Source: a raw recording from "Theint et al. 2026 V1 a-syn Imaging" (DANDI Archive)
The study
Lewy body dementias involve alpha-synuclein aggregates in cortical neurons and impaired visual perception. Thy1-jRGECO1a mice were injected in primary visual cortex (V1) with alpha-synuclein pre-formed fibrils, which seed aggregates, or with a control solution, then imaged awake through a cranial window over the following months.

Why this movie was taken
It is one of many recordings of spontaneous or grating-evoked activity, collected to compare neuronal activity between treatments and over time. Here the awake, head-fixed mouse faces a black screen, 1 month after injection; the file does not say which injection it got. The upper layers of V1 are imaged. jRGECO1a is a red calcium indicator that brightens when neurons and their processes fire; it does not report aggregates. Left: fluorescence (grey). Right: the same field as dF/F against each pixel's 30th percentile in this clip, 0% black to +108% white; faint flickering grain is photon noise. Pixels are 1.1 µm. The clip is a 59.6 s excerpt, 150 frames 0.4 s apart, each averaging 4 raw frames (10 Hz). Frames were rigidly aligned; motion in depth remains and bleaching is uncorrected. No stimulus events are recorded.

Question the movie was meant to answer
What spontaneous activity do V1 neurons show in darkness 1 month after injection: which cells brighten, when, how often, and together or separately?

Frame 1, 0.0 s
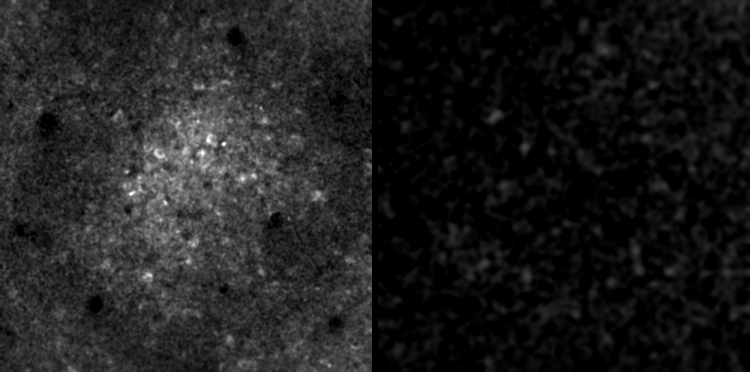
The upper layers of V1 hold excitatory pyramidal neurons embedded in a dense mesh of dendrites and axons, and in this Thy1 line many of those neurons carry jRGECO1a. When a cell fires, voltage-gated channels admit calcium, which binds the indicator and brightens it. The rise is fast, and in V1 layer 2/3 of Thy1-jRGECO1a mice the signal halves in about 110-180 ms (PMC6181368), so one 0.4 s frame can reveal a burst but not count its spikes, and a brief burst can be gone a frame later. Somata appear as small rings or spots, rings because an export signal keeps the indicator out of the nucleus (PMC4846379); the diffuse glow between them is neuropil. Some compact bright points may be indicator accumulated in lysosomes, as reported for jRGECO1a in other work (PMC4846379), rather than firing. The round dark gaps are probably blood vessels crossing the plane, which contain no indicator.

In darkness, recurrent cortical input, thalamic input and arousal can still drive firing. The recording asks which cells do so, and whether alone or together; the injection is unstated, so it cannot be tied to alpha-synuclein.

At this moment the network is quiet. Bright resting somata show almost no dF/F, so their brightness reflects indicator content or baseline calcium. The few faint dF/F spots barely exceed photon noise, and neither cells nor neuropil show a shared rise.

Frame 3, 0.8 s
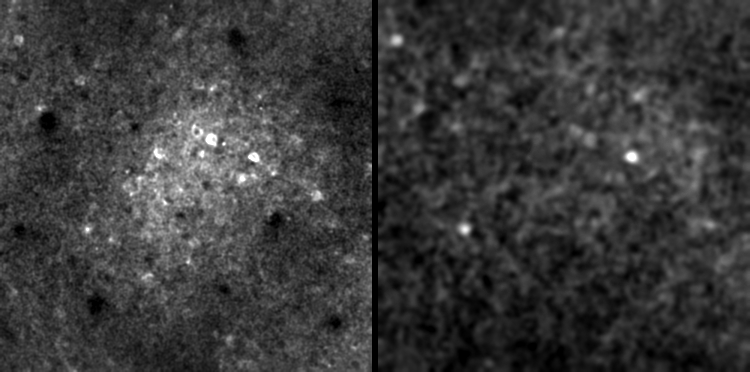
The network leaves its quiet state as a few scattered pyramidal neurons brighten in turn while neuropil activity builds around them. At 0.4 s a small set of somata rises, the strongest below the central cluster. By 0.8 s those have largely faded and a different set leads: one soma on the edge of the central cluster, at the top of the dF/F scale, and two far from it and from each other. Calcium in these neurons clears fast enough for such an abrupt swap, so the firing looks sparse and successive rather than one synchronous burst.

The neuropil rises together across the whole field by 0.8 s, by about 20% on average and most toward the upper right. It probably reflects calcium in many dendrites and axons receiving shared recurrent, thalamic or arousal-related input. In other V1 recordings neuropil fluctuates coherently over at least 200 µm while single cells correlate weakly (PMC5519560), which would fit a broad rise around a few strongly firing somata. The resting rings and compact points keep their arrangement, so a depth shift is an unlikely cause, although a small one, or a general change in brightness, cannot be fully excluded.

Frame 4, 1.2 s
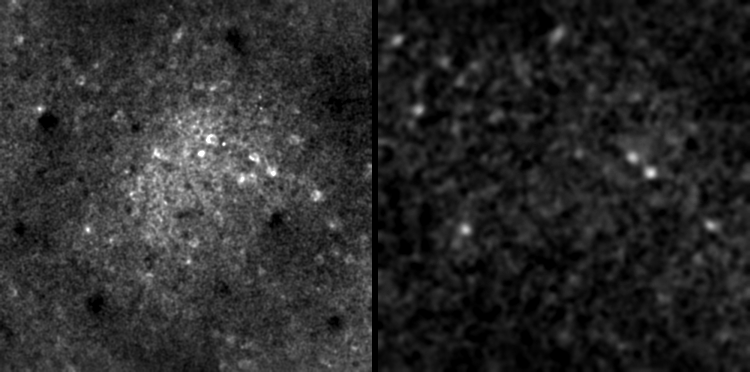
Activity stays sparse but passes to another pyramidal neuron. The soma that led at 0.8 s falls to an intermediate dF/F, as expected while calcium is pumped out and the indicator releases it, and a neighbour about 25 µm away becomes one of the brightest cells. They may share local or common input, but one such sequence cannot show that the first drives the second. The two distant somata remain elevated though dimmer, and a few other scattered spots strengthen modestly, so the cells' signals overlap rather than forming a single burst.

The diffuse neuropil rise halves but does not end. The neighbour brightens while the neuropil around it is falling, so its transient is its own and not a share of the broad signal. This suggests two levels of activity: a shared fluctuation in fine processes, and separately timed firing in a few somata.

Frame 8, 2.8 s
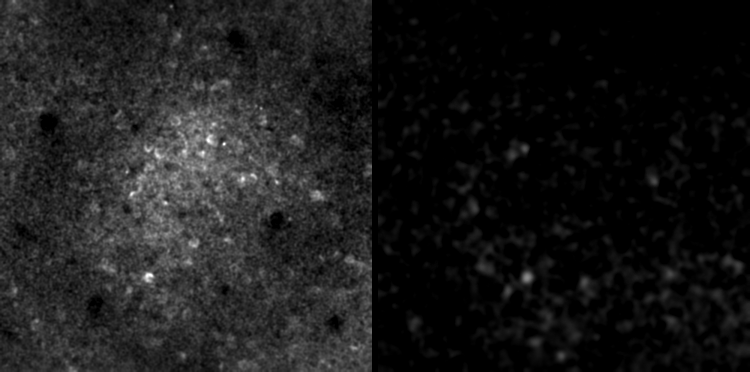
Firing keeps passing between scattered pyramidal neurons, then the field grows quieter. At 1.6 s a soma about 50 µm from the right-hand vessel reaches the top of the dF/F scale, with two weaker cells below it and one strong cell far away near the upper edge. The leading soma is much dimmer by 2.0 s and gone by 2.4 s, the fast rise and sub-second decay expected of a brief burst. A different soma, below the cluster, then brightens and still stands out at 2.8 s, so its firing probably continued or recurred.

The neighbour that led at 1.2 s is back near its surroundings within one frame. With a half-decay below 0.2 s, that is what a short burst should do.

The neuropil surges again at 1.6 and 2.4 s, by roughly 15% and 11%, and has subsided by 2.8 s, a little more in the upper field. Because the baseline is each point's 30th percentile, a value just below it marks one of the quieter moments and does not mean silence. The widespread fall is consistent with shared input ebbing, while the soma below the cluster shows that single cells still fire through it.

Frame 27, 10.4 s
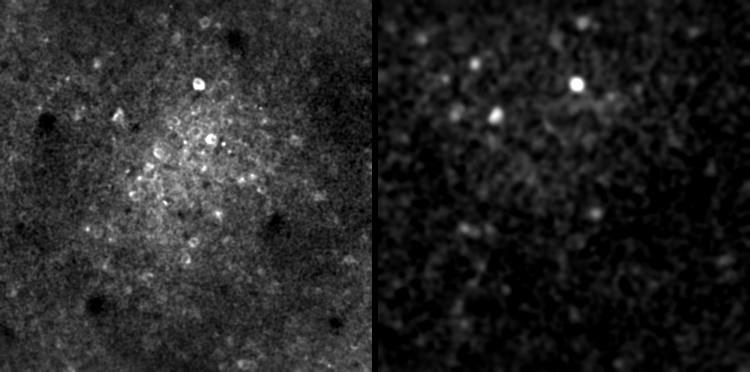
The network alternates between short active spells and near-silence, and each spell recruits a different mix of pyramidal neurons. It drops to a deep lull at 3.2 s. The brightest resting soma of the central cluster then rises at 4.0 s, eases, and peaks at 4.8 s. It is still partly elevated at 5.2 s, when a close neighbour and a soma above the cluster join. Most cells are quiet at 6.4 and 8.0 s. Two other cluster neurons flare at 9.2 s, one of them on the cluster's upper left. That cell is back at baseline by 10.4 s, while the other stays near the top of the scale until 10.0 s and is still about half raised at 10.4 s, so it probably kept firing. By 10.4 s the soma above the cluster reaches the top of the scale with an almost equally strong cell and a weaker one to its left.

That upper soma has returned to baseline between its two rises, so it probably fired in separate episodes. Neuropil rises by 6-8% in the spells at 5.2, 9.2 and 10.4 s, at 10.4 s mainly in the upper field where the leading somata lie. Fluctuating recurrent or arousal-related input shared by processes and somata could explain this coupling.

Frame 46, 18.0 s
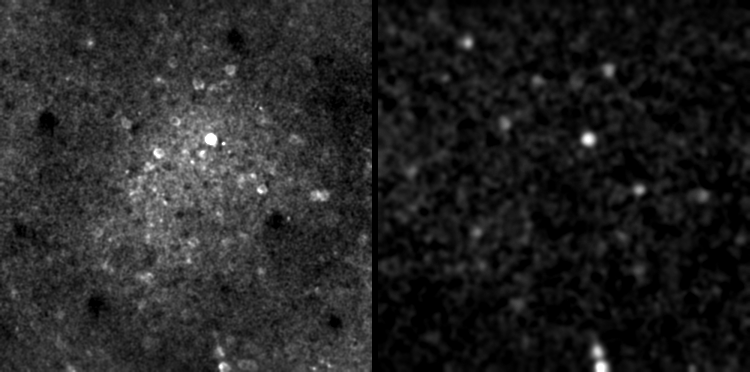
The network keeps handing activity from one sparse group of pyramidal neurons to another, and these groups mix near and distant cells. The soma above the cluster is back at baseline by 11.6 s, and a cell near the upper edge flares at 12.8 s and stays raised for over a second. A soma beside the upper left vessel is strongly raised for most of 14.0 to 15.6 s, consistent with sustained or repeated firing. At 15.6 s a different upper soma, weakly raised at 10.4 s, also reaches the top of the scale while neuropil lies near baseline.

Neuropil then rises by 8-9% across the field from 16.4 to 17.2 s, as four scattered somata flare at 16.4 s, one of them at the lower edge still strong at 16.8 s. Shared input could raise fine processes and recruit a few cells at once, and the cells remain far apart rather than forming a local patch.

The soma above the cluster is raised again at 17.2 and 17.6 s. By 18.0 s the brightest resting soma gives another strong transient, so its firing recurs. A bright cell at the lower edge carries an elongated signal, perhaps soma plus dendrite or two adjacent cells.

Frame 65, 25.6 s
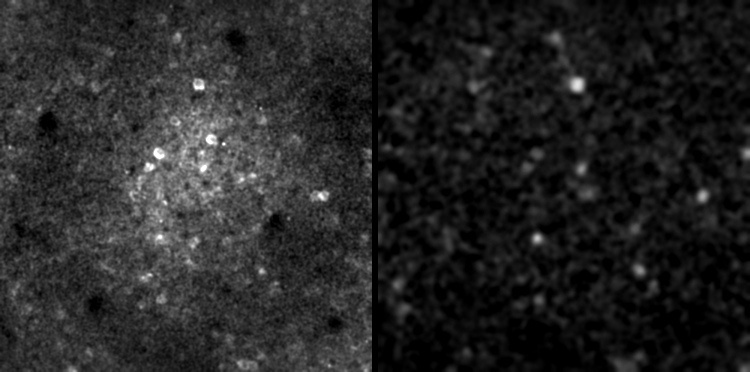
Individual pyramidal neurons now show repeated activity, yet they do not recur as a fixed group. The whole field dips for one frame at 18.4 s, cells and neuropil together. The brightest resting soma is at baseline at 19.2 s and rises again, more weakly, at 20.4 s, probably a separate burst. The upper-left cluster soma peaks at 19.2 s and is still raised at 20.4 and 21.6 s, far longer than indicator decay allows, so it probably kept firing. A cell beyond the right-hand vessel flares at 19.2 s, fades, and peaks again at 25.2 s, declining by 25.6 s.

At 21.6 s, that upper-left soma and one about 18 µm away are raised together with a weaker third spot, possibly through shared local input, although optical spillover could contribute. The strongest event follows at 22.0 s, when the soma above the cluster goes off the top of the scale, with neuropil around it raised most in the same upper part of the field. The soma fires strongly again at 25.6 s.

Neuropil rises by about 8% at 23.2 s, then falls across the whole field to a low at 24.0 s. One upper-edge soma flares at 24.4 s, so single cells can burst while shared activity is low.

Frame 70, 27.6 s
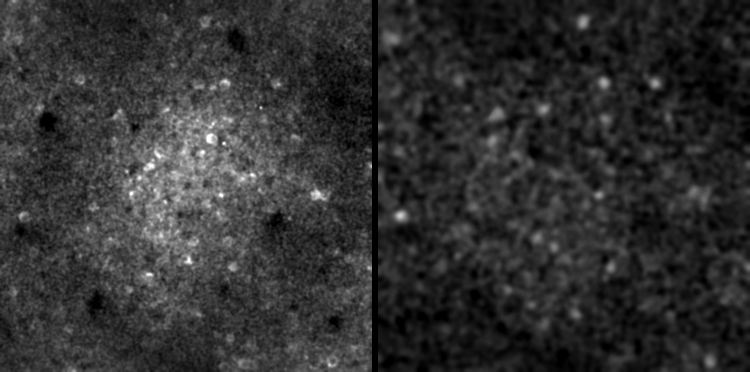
The network runs through another brief spell, led by the soma above the cluster, and then quietens before the neuropil and a new set of neurons rise together. That soma reaches the top of the scale at 26.0 s, is intermediate at 26.4 s and near baseline by 26.8 s. This stepwise fall fits calcium clearance and indicator unbinding as firing ends. The brightest resting soma joins it only at 26.0 s, a further burst, so the two overlap without sharing a time course.

Neuropil stays 8-11% raised through 26.8 s, while a few cells lower in the field rise at 26.4 and 26.8 s. At 27.2 s little beyond one cell beside the upper left vessel is clearly raised, the same cell that fired around 14 to 15 s.

By 27.6 s neuropil rises by about 14-16% in every part of the field, one of the larger shared surges so far, and scattered somata, mostly in the upper field, brighten with one beside the left-hand vessel. Resting rings and compact points keep their places, so shared recurrent, thalamic or arousal-related input is a better explanation than a change of depth, though its source is not recorded.

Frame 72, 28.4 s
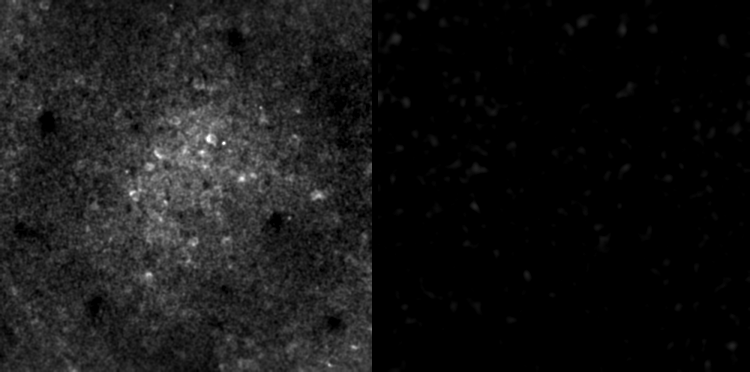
The shared surge of the previous moment ends in a sudden, field-wide lull. By 28.0 s most somata raised at 27.6 s are near baseline, including the one beside the left-hand vessel, as brief bursts should be after two or more indicator half-decays. A cell at the lower right edge remains raised, while one to the left of the right-hand vessel and one below the cluster brighten modestly.

At 28.4 s neuropil and somata drop to one of the lowest levels so far, from about 8% above baseline to 8% below it within 0.4 s, almost equally in every part of the field. Calcium in fine processes can clear that fast with this indicator, and somata that were not firing fall as well because their signal includes surrounding neuropil. The compact points stay bright and the known rings stay in place, which leaves little room for a large movement in depth. A drop in shared synaptic drive or arousal is therefore the likeliest cause, although a small movement or a general brightness change cannot be excluded. Brief firing in single cells appears to pause in this frame too.

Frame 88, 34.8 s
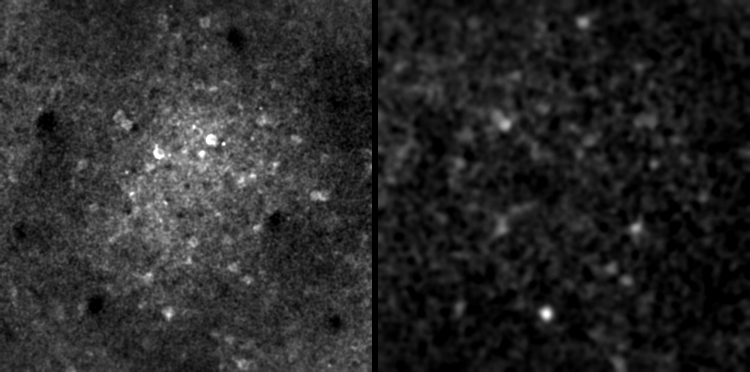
The lull at 28.4 s, which lasts through 28.8 s, does not silence the network for long, and sparse firing is visible again. The upper-left cluster soma reaches the top of the dF/F scale from 30.0 to 30.8 s, overlapping with one at the left-hand edge, and weaker cells near the upper edge join at 30.4 s. The soma above the cluster bursts at 31.2 s as the upper-left soma declines, and both are near baseline by 31.6 s. Neuropil and quiet cells sink again at 31.6 s and most deeply at 33.6 and 34.0 s, a second field-wide lull, with the resting rings still in place.

Different neurons lead at 32.8 s. One near the lower edge, raised at 30.4 and 31.2 s, rises again then, fades, and is strongest at 34.8 s, so it probably fired in separate bursts. At 34.8 s it is joined by a soma beside the right-hand vessel, an adjacent upper-left pair and a branched signal that may be a soma with a dendrite. Neuropil rises with them, most in the upper left, which suggests shared input returning unevenly across the field.

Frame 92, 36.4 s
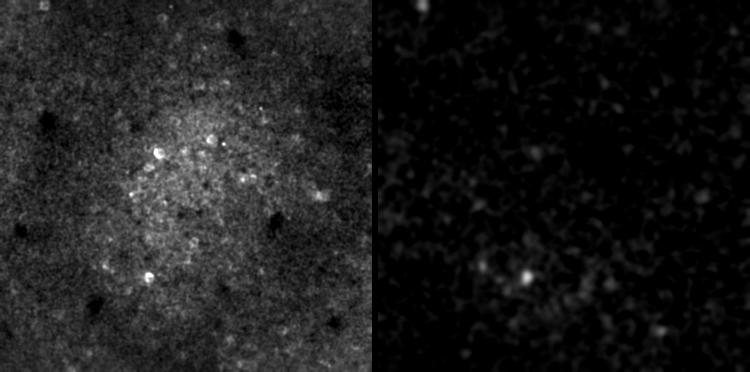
The 34.8 s spell winds down as firing passes to other pyramidal neurons. The lower-edge soma is weak by 35.2 s and gone by 35.6 s, so its repeated activity has probably ended. At 35.2 s the brightest resting cluster soma and a distant soma at the right edge reach the top of the dF/F scale together, then both fall through lower values to near baseline by 36.0 s. Such a staged decay fits brief bursts followed by calcium clearance, though one coincidence does not establish a shared input.

Two adjacent somata left of the cluster's centre rise at 35.2 s. By 35.6 s the upper one has faded and the lower one is stronger, and both are weak at 36.0 s. Neighbours under 20 µm apart can therefore fire with separate timing.

Neuropil is raised by 7-10% through 35.6 s, most in the upper left at 35.2 s, and falls back to baseline across the field by 36.0 s, staying there at 36.4 s. A soma below the cluster nevertheless brightens strongly at 36.4 s, with a weaker one to its left, so firing continues while shared activity is low.

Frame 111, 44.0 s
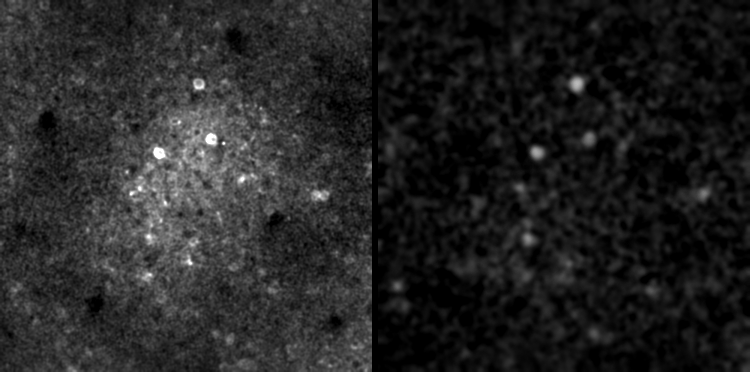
The network drops to near-silence, then recovers through a small set of cluster neurons, one of them bursting again and again. The soma below the cluster that led at 36.4 s is near baseline by 37.6 s, after another brief field-wide lull at 37.2 s, and one left of the right-hand vessel leads instead. At 38.4 s a cluster soma and a cell toward the right edge fire, and at 38.8 s activity has moved to the periphery: the recurring soma beside the upper left vessel and several near the lower edge. By 40.0 s only weak spots remain and neuropil is low.

The upper-left cluster soma begins to rise at 40.4 s and reaches the top of the scale by 41.2 s. One above the right-hand vessel joins only at 41.6 s and is near baseline at 42.0 s. The upper-left soma also falls to less than half at 42.0 s, returns to the top at 42.4 and 42.8 s, dips again at 43.2 and 43.6 s and rises once more at 44.0 s. Such a series means repeated bursts, not one held transient or slow indicator decay, and the two cells' different onsets give little support for a common trigger. The soma above the cluster rises at 43.6 and 44.0 s, a renewed episode.

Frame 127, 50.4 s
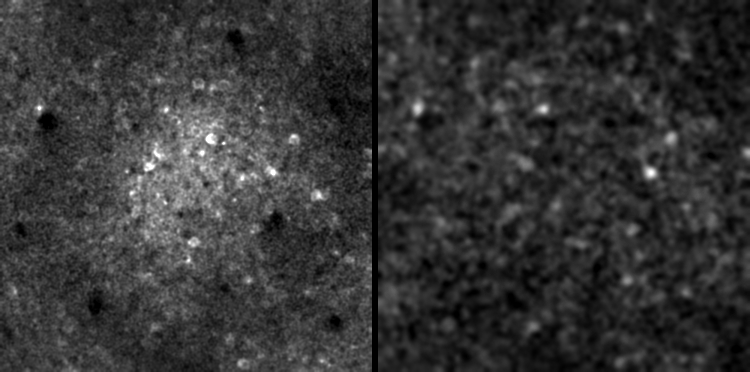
The bursting in the cluster winds down, and shared neuropil activity swings repeatedly between surges and lulls. Neuropil rises by about 11% at 44.4 s as somata to the lower right and left of the cluster flare. The soma above the cluster reaches the top of the dF/F scale at 45.2 s, while the upper-left cluster soma is strong again at 44.8 and 45.2 s, almost 4 s after its first peak, so its train of bursts continued. Another soma, left of the right-hand vessel, flares at 45.6 s. Both cluster cells are much weaker at 46.0 s and at baseline by 47.2 s.

Neuropil dips at 47.2, 48.4 and 49.2 s, but between them it surges by 11% at 47.6 s, when a soma up and to the right of the one above the cluster goes off the scale. These are brief, separate lulls, and rings and compact points stay recognisable through them, so synaptic drive or arousal probably fluctuates within a second. The soma beside the upper left vessel flares at 48.4 s and stays raised.

Two further somata reach or approach the top at 50.0 s, and by 50.4 s neuropil is about 17% raised everywhere, the broadest rise since 0.8 s. The perivascular soma is joined by one above the right-hand vessel that was weakly raised at 46.0 s, so shared input is probably returning while individual cells keep separate timing.

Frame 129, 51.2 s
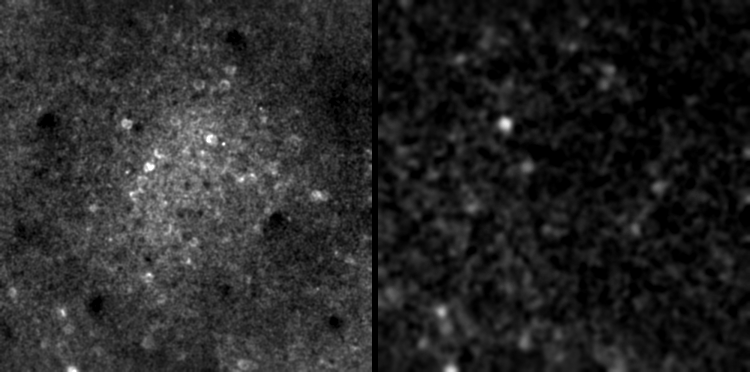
Activity moves from neurons near the right-hand vessel to a new set left of the cluster and at the lower edge, while the neuropil surge subsides. At 50.8 s the strongest soma above the right-hand vessel gives way to an adjacent cell, and others nearby and one near the upper edge are raised. Several of these signals look widened or doubled sideways, although the compact point beside the cluster stays sharp, so a brief sideways movement probably distorts this apparent handover.

Neuropil is still about 15% raised at 50.8 s and has roughly halved by 51.2 s, remaining above baseline everywhere and highest toward the lower left. Shared input to the fine processes is probably fading. The rings look normal again at 51.2 s, so the movement does not explain this fall. A soma left of the cluster, moderately raised at 50.8 s, reaches the top of the dF/F scale at 51.2 s, so it is probably firing. Two cells toward the lower left and lower edge brighten in the same frame; both have fired in earlier spells, which supports real transients here.

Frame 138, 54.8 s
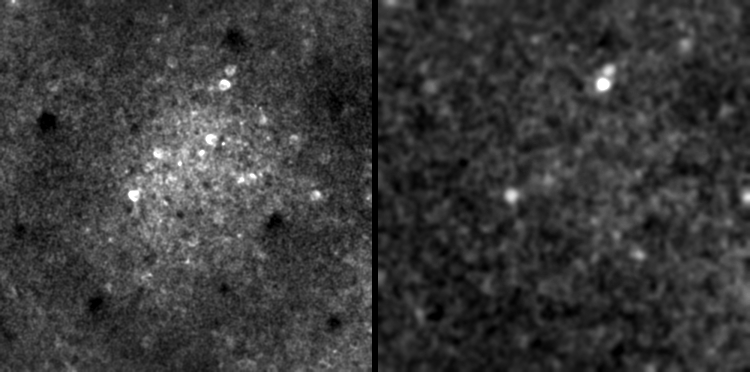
The network passes through another lull, then one cluster neuron bursts before other cells and the neuropil rise together. At 51.6 s activity is confined to a patch at the lower left, where several somata and the neuropil between them brighten while the rest of the field is near baseline, a local event like the one at 8.4 s. The left-of-cluster soma is gone by 52.0 s, leaving the brightest resting soma and a few weaker cells raised while neuropil is already below baseline. By 52.8 s almost no cell stands out. This low lasts from 52.0 to 53.2 s, one of the longer lulls, with vessels, rings and compact points unchanged, so reduced synaptic drive or arousal is plausible.

The brightest resting soma reaches the top of the scale at 53.6 and 54.0 s, is intermediate at 54.4 s and near baseline at 54.8 s. Its fall between 52.0 and 53.6 s indicates separate bursts. At 54.8 s the lower of two adjacent somata, up and to the right of the soma above the cluster, abruptly takes over with its partner, a cell at the cluster's left edge and one at the right edge. Neuropil rises by about 20% across the field in the same frame, so returning recurrent, thalamic or arousal-related input has probably raised processes and several somata together.

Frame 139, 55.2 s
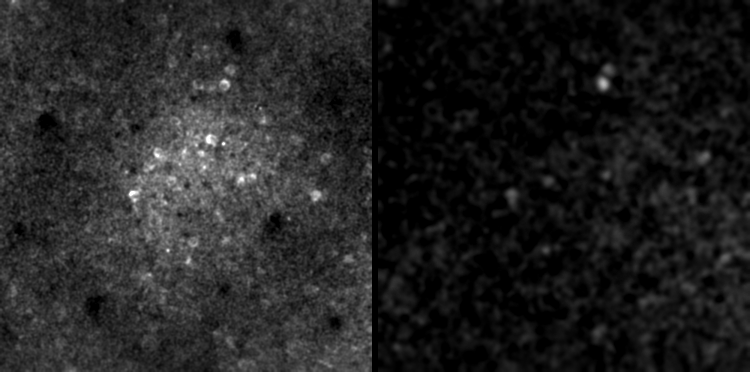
The spell that began at 54.8 s is already subsiding. The lower soma of the adjacent pair falls from the top of the scale to about three quarters of it, its partner and the cell at the cluster's left edge become weak, and the raised cells at the right and upper right edges return to near baseline. With an indicator that halves in under 0.2 s, calcium clearance after brief bursts can account for this. The leading soma still stands well above its surroundings, so it either admitted more calcium or fired longer.

Neuropil falls from about 20% above baseline to about 4% within the same 0.4 s, reaching baseline at the upper left and staying slightly raised on the right. Shared input therefore seems to have come as a pulse shorter than half a second. The resting rings and compact points remain in their usual arrangement, so tissue movement is not needed to explain the joint decline of somata and neuropil.

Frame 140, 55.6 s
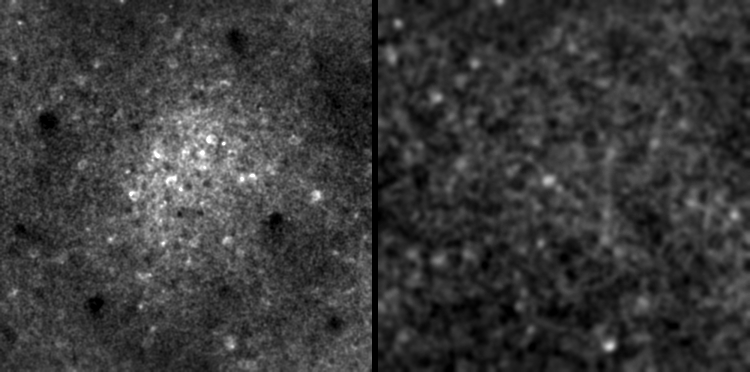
A second shared pulse follows the first within a second, while strong firing moves away from the pair above the cluster. Neuropil rises again by about 20% in all parts of the field. A cell near the lower edge leads, a cluster neuron that was weakly raised at 55.2 s strengthens to a similar level, and a few small spots appear in the upper left.

The lower soma of the pair is dimmer but still above its resting level, and its partner is back at rest. Both resting rings stay recognisable, so their fading fits calcium clearance after the burst at 54.8 s.

The return of the neuropil surge with a different set of somata suggests that shared drive can recur quickly without recruiting the same cells. Faint thin lines right of the cluster may be dendrites or axons carrying calcium during the surge, though a slight change of plane bringing them into view cannot be excluded.

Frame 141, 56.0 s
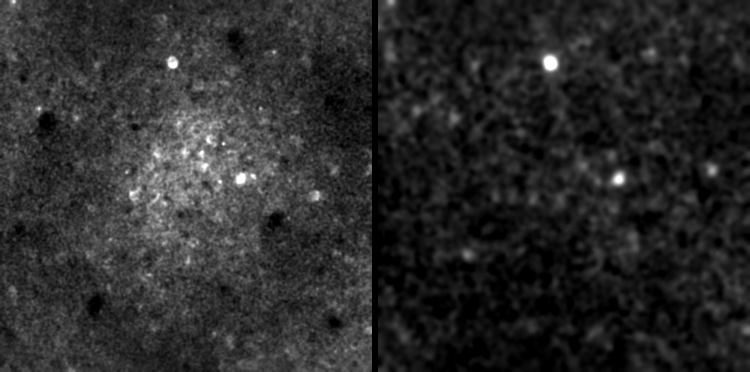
Two widely separated pyramidal neurons fire strongly within the same 0.4 s, while the shared neuropil surge halves. A soma well above the cluster, only a faint ring at 55.6 s, goes off the top of the dF/F scale, and one on the cluster's right side also reaches it. The latter's immediate neighbour does not rise, so this looks like a fast calcium influx in one cell rather than tissue movement, which would probably have affected both. Their shared onset could reflect common recurrent input or chance. A weaker soma near the right edge rises too, but less securely.

The cluster neuron that strengthened at 55.6 s and the lower-edge cell drop to near baseline, as brief bursts should with this indicator. Neuropil falls from about 20% to 10% above baseline, most in the lower field. The thin lines vanish with it; a short calcium signal in those processes and a brief change of plane would both look like this.

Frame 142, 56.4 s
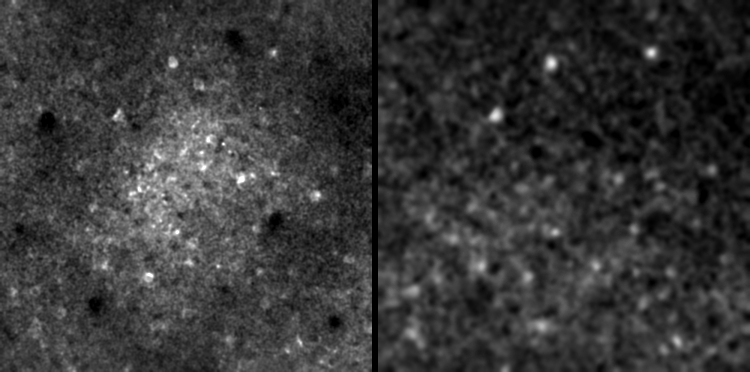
Activity spreads to more pyramidal neurons than at any earlier moment, as a shared neuropil surge rises again. About fourteen scattered somata exceed 60% dF/F in this frame, against a typical two, and neuropil is about 18% raised over the field, most toward the lower left. Because many somata stand out from the neuropil around them, this is the best case so far for common input reaching many cells at once. It still does not become an all-cell burst, since most visible somata stay near their resting level. A slight tilt could add to the lower-field rise, but the resting rings largely keep their places.

The two cells that fired together at 56.0 s now diverge. The soma well above the cluster stays strongly raised, though dimmer, while the one on the cluster's right side falls to a weak dF/F. That cell's resting signal remains visible beside its unchanged neighbour, so calcium clearance after a short burst is a good explanation. The upper soma probably had a larger calcium load or fired a little longer. One soma toward the upper right and another right of the upper left vessel brighten strongly, each well above its surroundings, which favours firing of their own.

